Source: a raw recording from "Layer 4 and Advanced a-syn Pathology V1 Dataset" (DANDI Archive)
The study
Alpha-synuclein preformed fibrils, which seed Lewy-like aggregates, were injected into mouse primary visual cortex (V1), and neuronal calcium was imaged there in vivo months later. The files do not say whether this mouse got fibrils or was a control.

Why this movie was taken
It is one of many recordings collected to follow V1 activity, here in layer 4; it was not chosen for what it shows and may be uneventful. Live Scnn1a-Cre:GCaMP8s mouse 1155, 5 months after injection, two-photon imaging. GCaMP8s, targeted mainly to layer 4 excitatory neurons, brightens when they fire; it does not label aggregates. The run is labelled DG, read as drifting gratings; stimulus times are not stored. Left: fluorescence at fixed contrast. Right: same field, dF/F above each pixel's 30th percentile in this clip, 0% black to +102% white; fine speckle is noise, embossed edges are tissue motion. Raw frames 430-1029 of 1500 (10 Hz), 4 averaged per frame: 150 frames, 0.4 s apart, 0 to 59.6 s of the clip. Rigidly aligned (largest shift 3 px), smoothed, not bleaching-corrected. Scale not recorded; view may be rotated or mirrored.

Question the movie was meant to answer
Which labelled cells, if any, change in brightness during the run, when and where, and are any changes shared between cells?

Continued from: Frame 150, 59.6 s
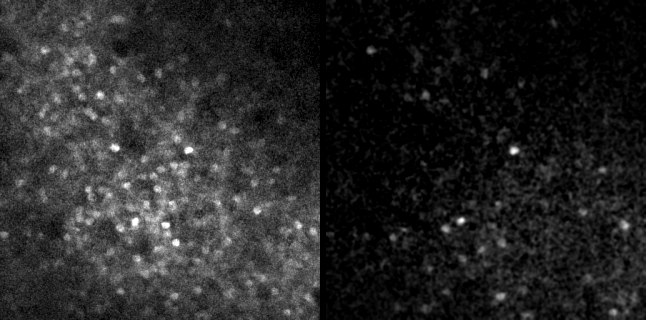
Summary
Layer 4 excitatory neurons in V1 receive thalamic visual input, amplify it through recurrent excitation and are kept sparse by inhibition (known from other work). GCaMP8s reports the calcium that enters when they spike. In this movie a minority of neurons are active at a time, and the active set keeps changing. A lower-cluster neuron ramps up from 3.2 s and falls silent with most of the opening set by about 7.6 s; an upper-cluster neuron leads from 9.2 s and stays strong past 12 s as activity builds along the lower edge and flank. Recruitment broadens at 20.0-25.2 s. Two neurons build to dominate near 30.0 s beside a persistent far-edge cell. Near 43 s about half the raised cells are replaced, led by an upper-cluster and a mid-field neuron that both last over 10 s; a lower-cluster neuron joins at 49.6 s. From 58.8 s somata and neuropil rise together on the lower flank. Many responses last seconds, probably through repeated spiking. No population-wide burst appears.

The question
Partly answered. Individual somata in the lower, upper and mid-field clusters, on the flanks and at the far edge clearly brighten and fade. The frames at 16.8 and 30.4 s show different dominant neurons, bright in raw fluorescence as well as dF/F. Several changes look shared: the ending of the opening set by 7.6 s, two brief responses from 10.8 s, the lower-cluster group at 24.0-24.4 s, the group at 42.8-43.6 s and the lower-flank rise at 58.8 s. With so many slow responses overlapping, most joint onsets are no larger than chance timing would give; the one near 43 s is borderline. Turnover does cluster in time, most strongly around 12-16 s. Field-wide lifts and drops, as at 8.0 and 42.4 s, leave the pattern of unresponsive structure nearly unchanged, so overall brightness or widespread neuropil explains them better than refocusing. Without stimulus times, visual responses cannot be separated from spontaneous firing, nor can any effect of fibrils be judged.

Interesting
First, cells recruited within about 0.4-0.8 s (24.0-24.4 and 42.8-43.6 s) mostly part company within seconds. Shared input may start their firing while tuning, adaptation or inhibition sets its length; coincidence is possible. Confidence is moderate in the divergence, low in the cause. Repeated trials with logged gratings, trial-shuffled correlations and interneuron silencing would test this.

Second, some neurons ramp, hold or taper over seconds (3.2-4.4 s, 43.6-53.6 s), longer than GCaMP8s should need to clear one burst. This could reflect prolonged grating drive, recurrent excitation or altered calcium handling. Confidence is moderate that calcium stays raised, lower that spiking does. Cell-attached recording during imaging would tell.

Third, diffuse signal on the lower flank (43.6-44.8 and 58.8-59.6 s) rises far more than in the upper cluster or weakly labelled corner, and in the second case several somata start with it. In layer 2/3 of mouse V1, neuropil activity is known to be coherent over at least 200 µm (PMC5519560), so a regional neuropil response is plausible; out-of-focus cells or tissue motion remain possible. Confidence is moderate that the rise is regional, low in its cause. Volumetric imaging with a static red reference, or axon- and soma-targeted indicators, would separate these.

